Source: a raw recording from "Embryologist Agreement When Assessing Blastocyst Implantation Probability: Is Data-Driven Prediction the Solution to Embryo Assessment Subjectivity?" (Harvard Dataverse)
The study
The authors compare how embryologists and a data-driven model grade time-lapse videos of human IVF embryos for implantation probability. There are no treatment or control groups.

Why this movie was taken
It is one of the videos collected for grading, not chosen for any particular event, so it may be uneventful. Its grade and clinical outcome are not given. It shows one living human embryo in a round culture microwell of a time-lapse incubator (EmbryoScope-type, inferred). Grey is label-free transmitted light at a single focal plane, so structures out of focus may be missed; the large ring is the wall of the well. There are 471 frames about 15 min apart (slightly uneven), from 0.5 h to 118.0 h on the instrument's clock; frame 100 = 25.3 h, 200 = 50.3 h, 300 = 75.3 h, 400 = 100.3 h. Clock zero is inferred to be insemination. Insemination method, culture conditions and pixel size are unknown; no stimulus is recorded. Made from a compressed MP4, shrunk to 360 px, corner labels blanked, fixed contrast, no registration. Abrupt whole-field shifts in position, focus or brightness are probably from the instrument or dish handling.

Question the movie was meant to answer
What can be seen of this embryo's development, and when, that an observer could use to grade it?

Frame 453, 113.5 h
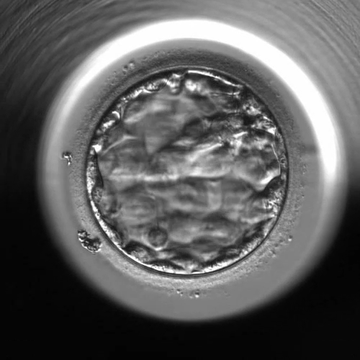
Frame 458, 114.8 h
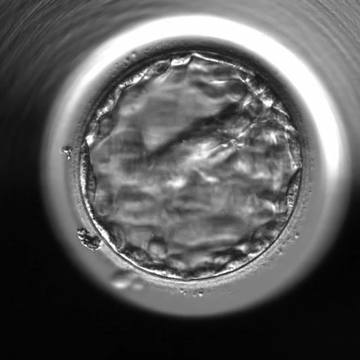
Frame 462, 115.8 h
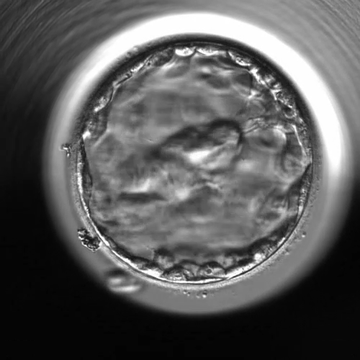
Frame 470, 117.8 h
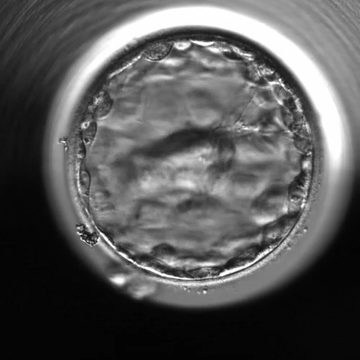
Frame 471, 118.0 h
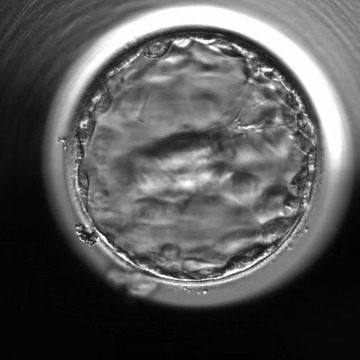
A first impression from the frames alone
Lobed material appears beside the zona during fast inflation, a possible small hernia at another depth. Seen: blurred paired bodies are present by 114.2 to 114.5 h beside an apparently unbroken zona, look larger by 115.8 h, and change lobing to 118.0 h without leaving that place. Inference: staying beside the coat and changing shape during inflation fit trophectoderm blebs pushed through a narrow opening out of focus. Known: in embryos made by ICSI, cells can herniate through the injection track while the zona is still thick; whether this embryo had ICSI is unknown. If real, it would change the grade from expanded to starting to hatch. Drifting debris remains a strong alternative.

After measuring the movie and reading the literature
Blurred lobes appear outside the swelling embryo's coat
As this one human embryo swelled quickly on day five, blurred, shape-changing lobes appeared beside its coat; cells starting to squeeze out through an opening the camera's focus missed is the likeliest cause, but no opening was seen.

First, what is missing. Whether these lobes are embryo cells needs another focal plane showing a neck through the coat, or the clinic's record. Neither exists here. The substitute test, whether lobe area follows embryo size, gave no reliable link.

What is seen, in one embryo: by eye, the space outside the lower-left coat is empty up to frame 455 (114.0 h by the frame spacing). At 456 a faint streak touches the coat's outer edge; then come two lobes, a rounded body, and a changing cluster, present in 15 of 15 frames from 457 to 471. The difference detector supports this from frames 457-458, rising to 1334 px at 465, with a control sector of zero in 17 of 17 frames. Its 83 px at 456 is a nearby debris clump, not the streak, and that clump contaminates later counts. A second circle fit disagrees about late size. I claim appearance, persistence and changing shape, not steady growth.

What is inferred: a small hernia of trophectoderm out of focus is the likeliest cause, about 60%. It fits the first contact with the coat, the timing during inflation, and the resemblance to the one clear hernia in the deposit, QJYW_161. The in-focus coat looks unbroken, no earlier track is visible, and 0 of 3 other movies show the same lobes; one of those three barely inflated and one is partly in shadow. The movie's one drifting smear behaved more rigidly than the lobes, but methods differed, and raw boxes showed the lobe region changing less than the true hernia. Loose pieces held in the narrowing gap, or detached expelled fragments, remain serious rivals. An association with two brief deflations is withdrawn, since the fitted circle moved at the same frames.

Could processing have made it? The compressed, shrunk, unregistered single plane cannot easily create bodies lasting 15 frames in one sector, with zero in the control. It can, however, hide a neck, merge separate pieces into lobes and make shape changes look larger. One plane is the main limit.

The cause of any opening is untested: ICSI, assisted hatching and natural thinning are all possible, and insemination method is unrecorded.

The source paper was not found. The nearest opened paper, PMC8933899, already describes herniation of one or a few trophectoderm cells as early hatching, and small slits as a route. What remains is a caution: if the hernia is real, a grader limited to this plane could score the embryo expanded when it has begun hatching (stage definitions). Other focal planes would settle it.

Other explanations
1. Separate debris or remnants caught in the gap between coat and well wall, or pushed from beneath the embryo: about 23%. For: out of focus, no neck, and the well image moves about 14 px in frames 455-471, so the gap narrows; confinement alone could hold pieces there. Against: the one drifting smear kept its form (correlation 0.67-0.96 over 12 steps, 11 of 12 above 0.8) while shifting by up to the 20 px search limit, whereas the lobes gave 0.32-0.77 over 14 steps. This comparison is weak: different search ranges, different backgrounds, an unstable mask around the lobes, and one smear. In raw boxes the lobe region changed less (0.81-0.97) than the real QJYW hernia (0.56-0.91), although the fixed coat dominates that box. 2. Fragments or dying cells expelled through the coat and now detached: about 14%. Fragments are visible inside the coat at 84-92 h in the supplied sheets; nothing measured excludes this. 3. Optical or compression artefact: about 3%. Against: control sector 0 in 17 of 17 frames and the bodies persist through 15 frames.

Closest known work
Nearest opened: PMC8933899 (passages). EmbryoScope human blastocysts, measured to 116 h; first hatching seen as herniation of one or a few trophectoderm cells, and it cites Inoue 2019 for herniation through a small slit in some ICSI blastocysts. Same: proposed event, instrument, approximate time. Differs: no out-of-focus lobe sequence in the passages read. Left as new: at most that a single focal plane may hide such a hernia, in one unproved case. PMC5760060 (passages): herniation through deliberate 25-30 micrometre holes; defines stage 5 as trophectoderm starting to herniate. PMC5911372 (passages): mouse, sperm-made breach. Inoue 2019 itself was not found and not read.

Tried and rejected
Withdrawn: that lobe area rises at two slight deflations (chord 238 to 233 px at 462-463; 241 to 238 at 468-469). The first fit gives rises at 2 of 2, but its embryo circle shrinks at both steps, which enlarges the counted region; the second fit gives 1 of 2 (938 to 1269, then 1035 to 383). Also rejected: area against radius (fits disagree); whole-movie smear tracking (locked onto embryo edges); raw-box correlations (dominated by the coat); early bottom-edge values of a check. No early coat slit or handling jump was found in the main movie; the same inspection finds the QJYW_161 cracks between 275 and 280 and a whole-field change at 279, but would miss an out-of-plane opening. Frame 186's single gap deviation is unexplained.

